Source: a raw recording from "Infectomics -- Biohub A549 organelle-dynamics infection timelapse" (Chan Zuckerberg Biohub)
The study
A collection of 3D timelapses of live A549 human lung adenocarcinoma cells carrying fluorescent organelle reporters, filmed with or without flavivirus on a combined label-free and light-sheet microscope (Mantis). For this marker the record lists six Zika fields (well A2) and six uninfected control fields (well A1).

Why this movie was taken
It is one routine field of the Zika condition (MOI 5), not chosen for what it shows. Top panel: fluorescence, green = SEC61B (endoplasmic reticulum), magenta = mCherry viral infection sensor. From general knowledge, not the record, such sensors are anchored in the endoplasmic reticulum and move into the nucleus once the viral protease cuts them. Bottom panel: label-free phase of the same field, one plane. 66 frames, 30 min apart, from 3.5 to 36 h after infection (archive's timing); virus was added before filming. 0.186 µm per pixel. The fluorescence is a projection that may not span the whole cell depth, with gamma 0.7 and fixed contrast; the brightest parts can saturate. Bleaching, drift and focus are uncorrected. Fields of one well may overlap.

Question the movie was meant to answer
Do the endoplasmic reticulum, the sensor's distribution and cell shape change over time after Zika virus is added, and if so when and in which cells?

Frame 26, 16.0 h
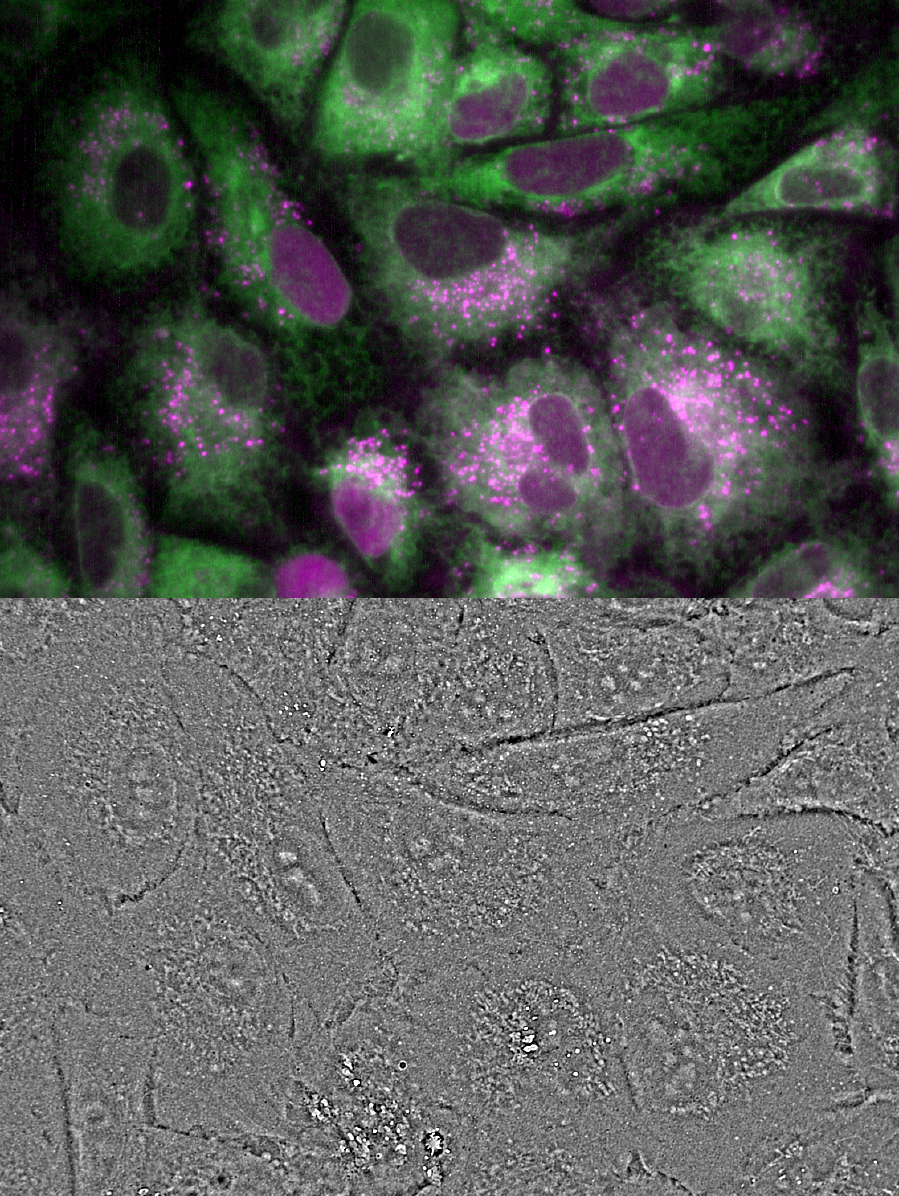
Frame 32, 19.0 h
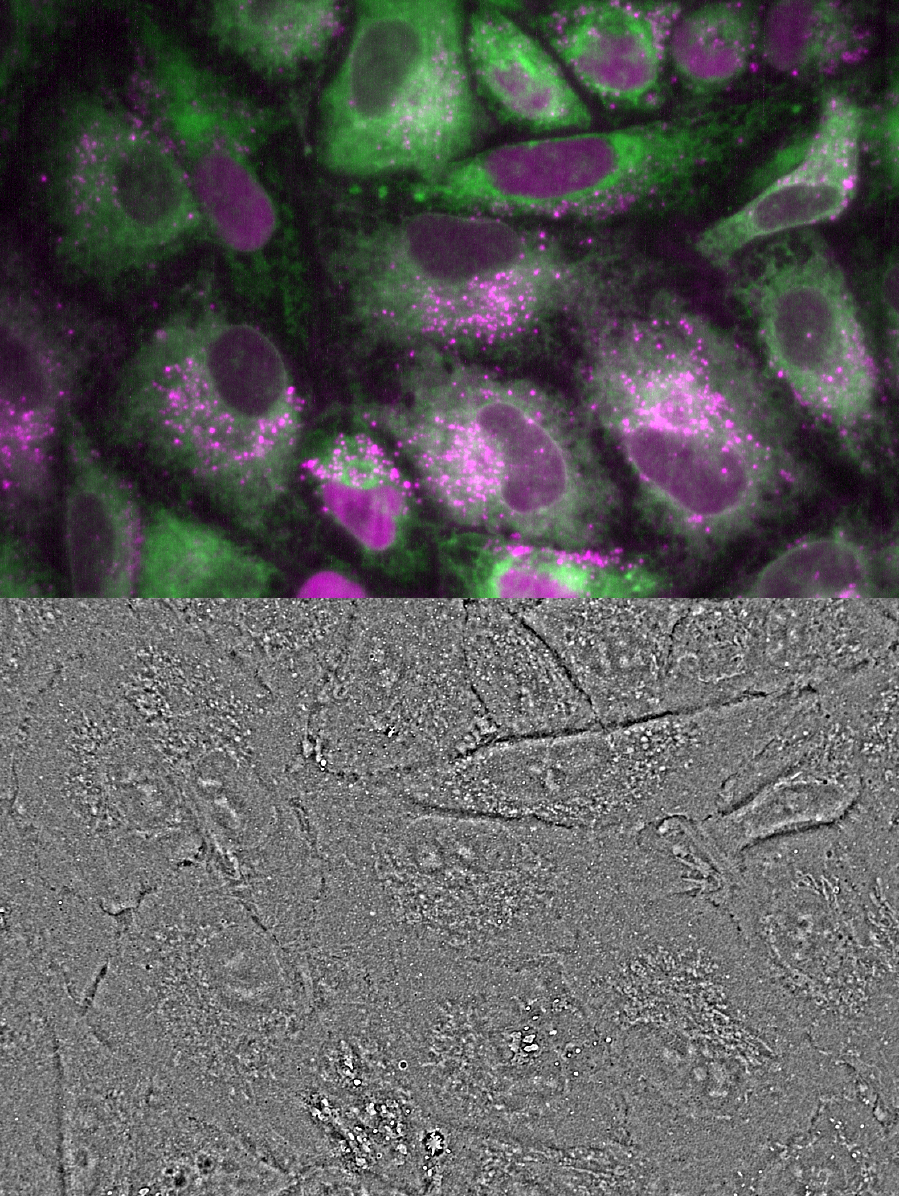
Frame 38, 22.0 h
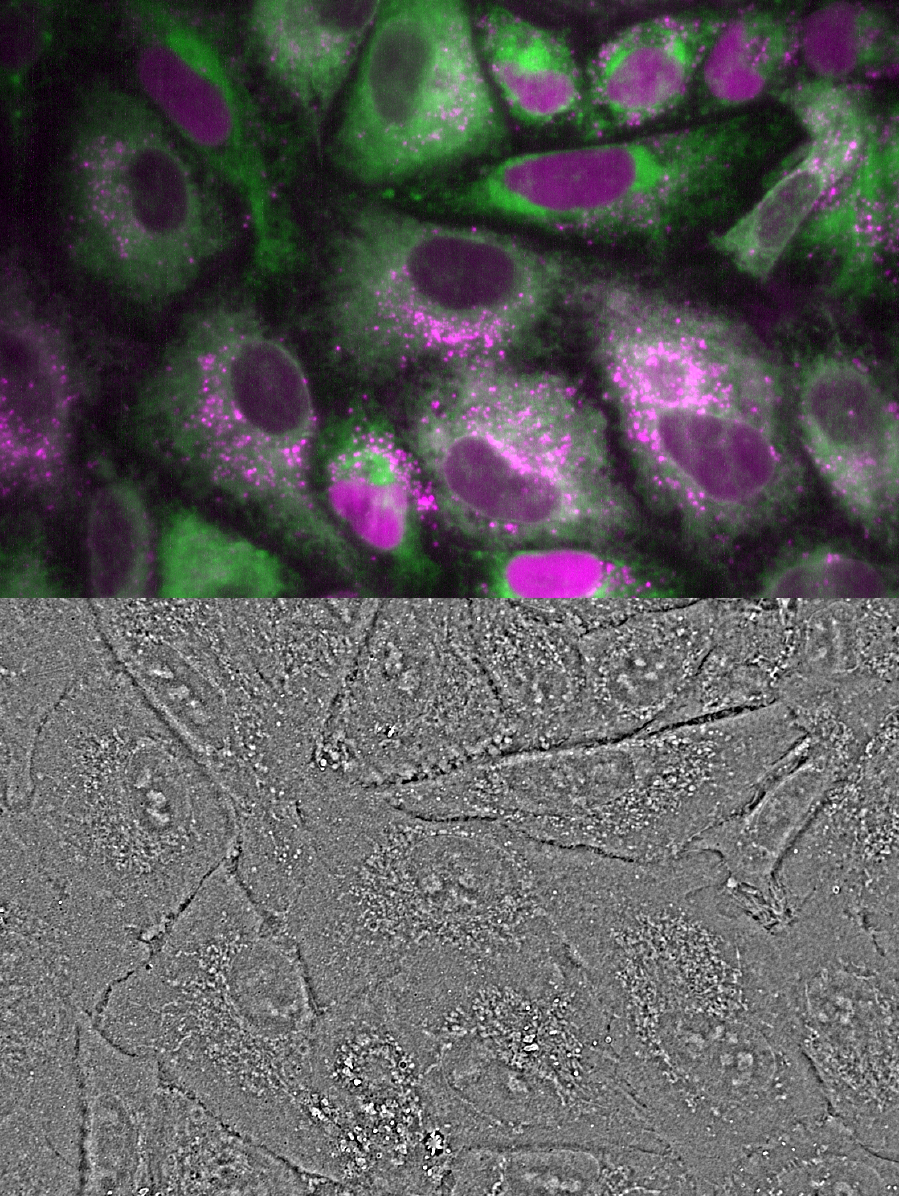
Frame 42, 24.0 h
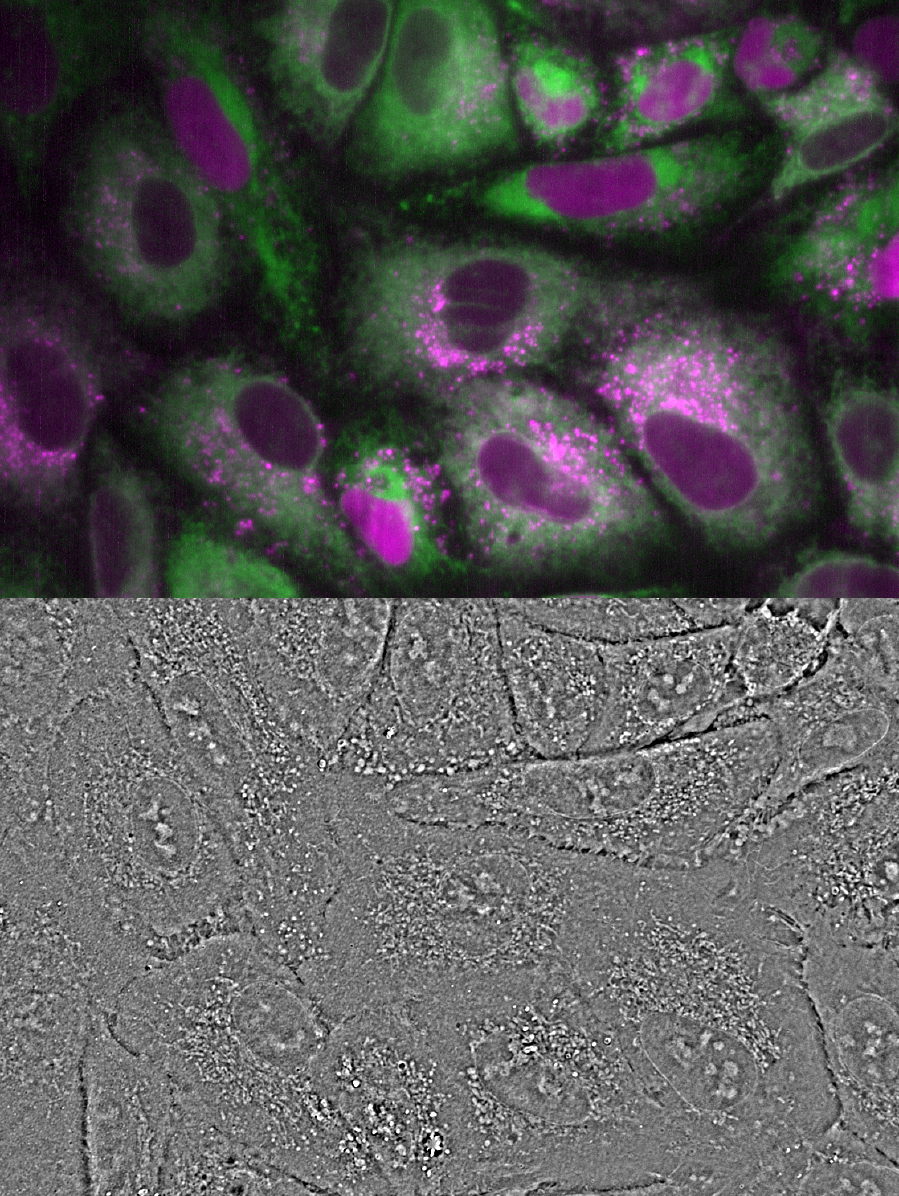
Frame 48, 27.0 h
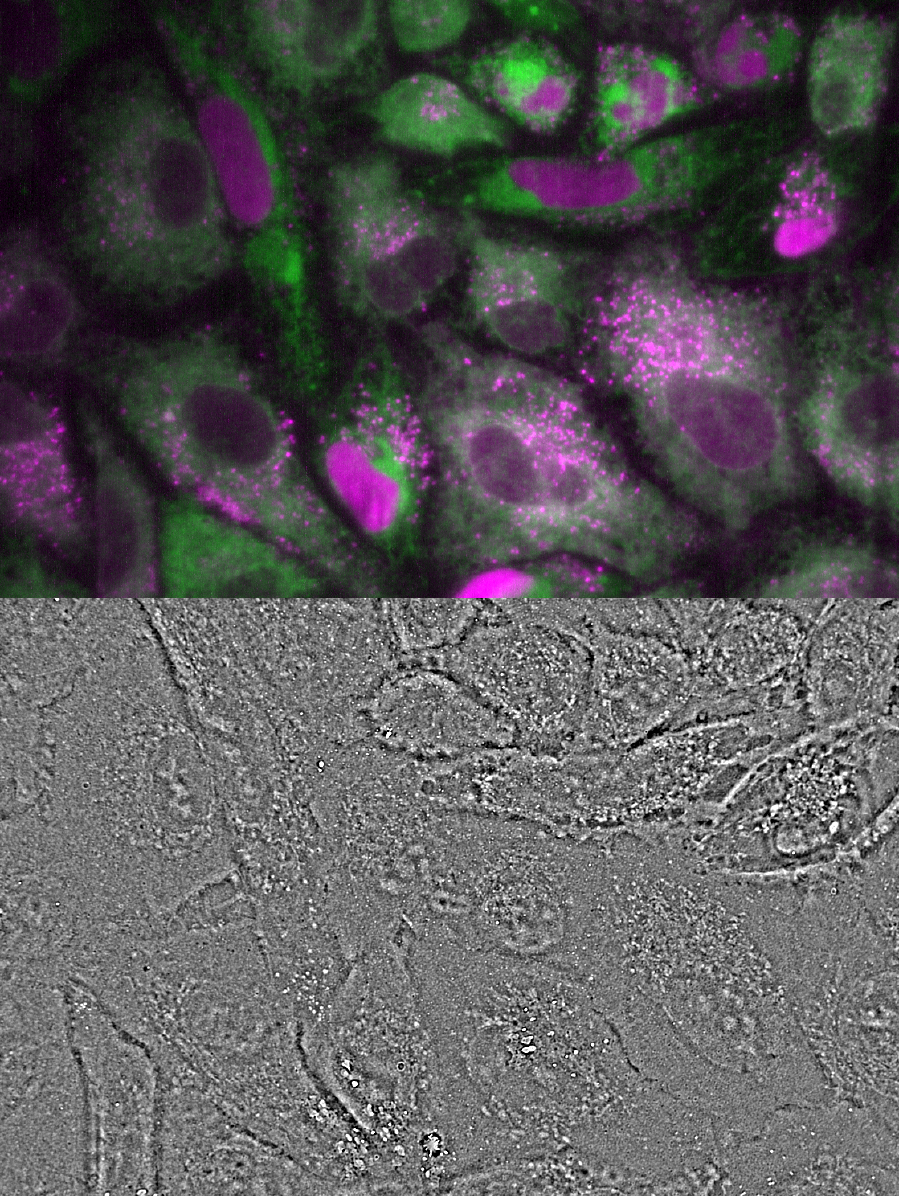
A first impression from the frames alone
The ER mass displaces the sensor puncta from the nucleus and leaves them as an outer shell. At 16 h the puncta sit directly against this nucleus, as in most cells. At 22-24 h SEC61B forms an arc, almost a hollow ring, next to the nucleus. By 27.5-36 h the order is nucleus, solid ER wedge, then puncta confined to the far side. The puncta are largely kept out of the ER mass. This suggests a new compartment occupies the zone next to the nucleus and excludes the puncta-bearing organelles (perhaps lysosomes), rather than all organelles crowding together as simple compaction would predict. The hollow-to-filled sequence may show how a replication compartment matures, but that is inference.

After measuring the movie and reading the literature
Zika-treated cells: dense ER mass largely lacks sensor dots
In a followed Zika-treated lung cell, and in about a quarter of the late measurements across four overlapping-prone fields, bright sensor dots were scarce inside a dense mass of endoplasmic reticulum beside the nucleus, which was rare in two uninfected fields; why they are scarce was not tested.

What is missing comes first: controls were not matched for cell compactness, no z data were available, and no marker identifies the dots or the mass. The cause is therefore untested.

In uninfected A549 cells the zone beside the nucleus is crowded: ER is dense there and sensor dots gather in it. In two control fields, and in four Zika fields early on, dots are about 1.6-2 times denser inside compact ER-rich areas than just outside.

In one Zika-treated cell this order breaks down, as the first reader said. At 16 h dots sit against the nucleus. From 17.5-19 h, earlier than stated, SEC61B draws a ring and the adjoining nuclear edge turns concave. One side thickens into a solid mass by 31-36 h. Over frames 44-66 the mass holds 7 dots in 203 µm² and the flank 94 in about 424 µm²; before frame 44 the difference is weak. The red channel alone shows a dark zone. A projection would show dots lying above or below the mass, so it is unlikely to create the gap, though it may miss depth.

Late in the Zika fields, 130 of 512 mass measurements had under half the flank's dot density, against 7 of 174 in controls and 2 of 113 early. These are repeated views of cells from one well per condition. Three-quarters of late masses did not meet the criterion, and the average late ratio, 0.96-1.31, means lost enrichment, not depletion. Late Zika masses also have higher ER contrast, which was not matched.

Several things count against a clean 'exclusion'. Dots remain in the ring's core to 27.5 h and between nucleus and mass to 31 h. In a second field a cell goes from ring (12-13.5 h) to ball (about 16 h) with dots around it, but pale spots lie inside the ball. At 36 h the target's dots lie beside the mass, not in a complete outer shell. A third cell re-sorts into nucleus, ER cap and dots without a clear ring. So a ring came first in 2 of 3 cells followed, and in the target it opens rather than fills.

The ER structure is known. PMC8699624 describes a toroidal or spherical Zika viroplasm beside a bean-shaped nucleus, with the centrosome in its core and Golgi at core and surface; PMC10754076 shows live ER concentration from 16 h. What I did not find in the passages read is the loss of sensor dots from the mass and its time course. Whether the dots are lysosomes, and whether they are pushed out or carried away, needs LAMP1, centrosome and dsRNA labels in 3D.

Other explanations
1. Compaction of a sick cell as sole cause: about 20%. The needed test, controls matched for cell compactness, was NOT run. For: the target cell is compact. Against: mixed rather than sorted contents would be expected; two other cells sort while still elongated or spread; compact ER areas in controls keep puncta at 1.6-2x flank density, but the control masses were chosen by ER brightness, not by cell shape.
2. Organelle transport in parallel with ER condensation, e.g. along the microtubule cage described in PMC8699624: about 30%. All pixels fit. Test needed: microtubule or motor perturbation; not possible here.
3. Projection: about 7%. See-through projection should show puncta above or below the mass, so scarcity is hard to create that way, but the projection may miss depth and no z data were available. It can create false overlap, e.g. the puncta in the core or ball.
4. Denser or brighter masses shift the score: a contributor. Median mass/flank SEC61B contrast is higher in late Zika (2.37-2.94) than controls (1.97-2.13), so the mask picks different regions. Not matched.
5. Bleaching, saturation or masking: about 3%. The target's SEC61B stays below saturation (max 0.89), and the red channel alone shows a dark zone.
6. SEC61B overexpression aggregates: about 5%; bright SEC61B control cells stay diffuse.

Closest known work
Nearest: PMC8699624 (opened, part read). Same: ZIKV condenses ER into a toroidal (60%) or spherical (19%) viroplasm beside a concave nucleus by 24 h; centrosome in core, Golgi at core and surface, microtubule cage. Differs: SNB19 cells, mainly fixed; no hits for lysosome or LAMP; no ring-to-solid transition in the passages read. What is left as new: scarcity of sensor puncta in the mass, and its time course in live A549 cells.
PMC10754076 (opened, part read): live ER clusters merging into perinuclear compartments of 50-300 µm² from about 16 h in HeLa; no hits for lysosome, ring, hollow.
PMC13517270 (opened, passages): toroidal RC in 96% with one strain; NS3 alone gives mostly spheres; Golgi at surface or core. Organelle displacement of that kind is therefore partly known for Golgi.
PMC9640912 (opened, passages): live ER and cleavable reporter in dengue; perinuclear ER rises with nuclear reporter; no layering in passages read.
PMC7708840 (abstract only): dense central ER matrix. PMC8435300 (abstract only): deranged-ER factories, Golgi barely visible.

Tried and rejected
Tests not run: controls matched for cell compactness or SEC61B contrast; separating sensor-positive from sensor-negative cells; per-cell rather than per-cell-frame counts; 3D position. Not possible here: LAMP1, centrosome, dsRNA, NS3 stains.
Failures: automatic nuclear tracking leaked into puncta before frame 42; segmentation runs 27 and 28 crashed and were replaced by seeded masks; masks failed at frames 29 and 31, judged by eye. The script's 'hole' area was zero in every frame, so the ring was not detected by measurement and rests on images alone. Frame-wise binomial p-values run from 7e-4 to 0.5, treat puncta as independent, and are not used as proof. Phase panel not analysed.

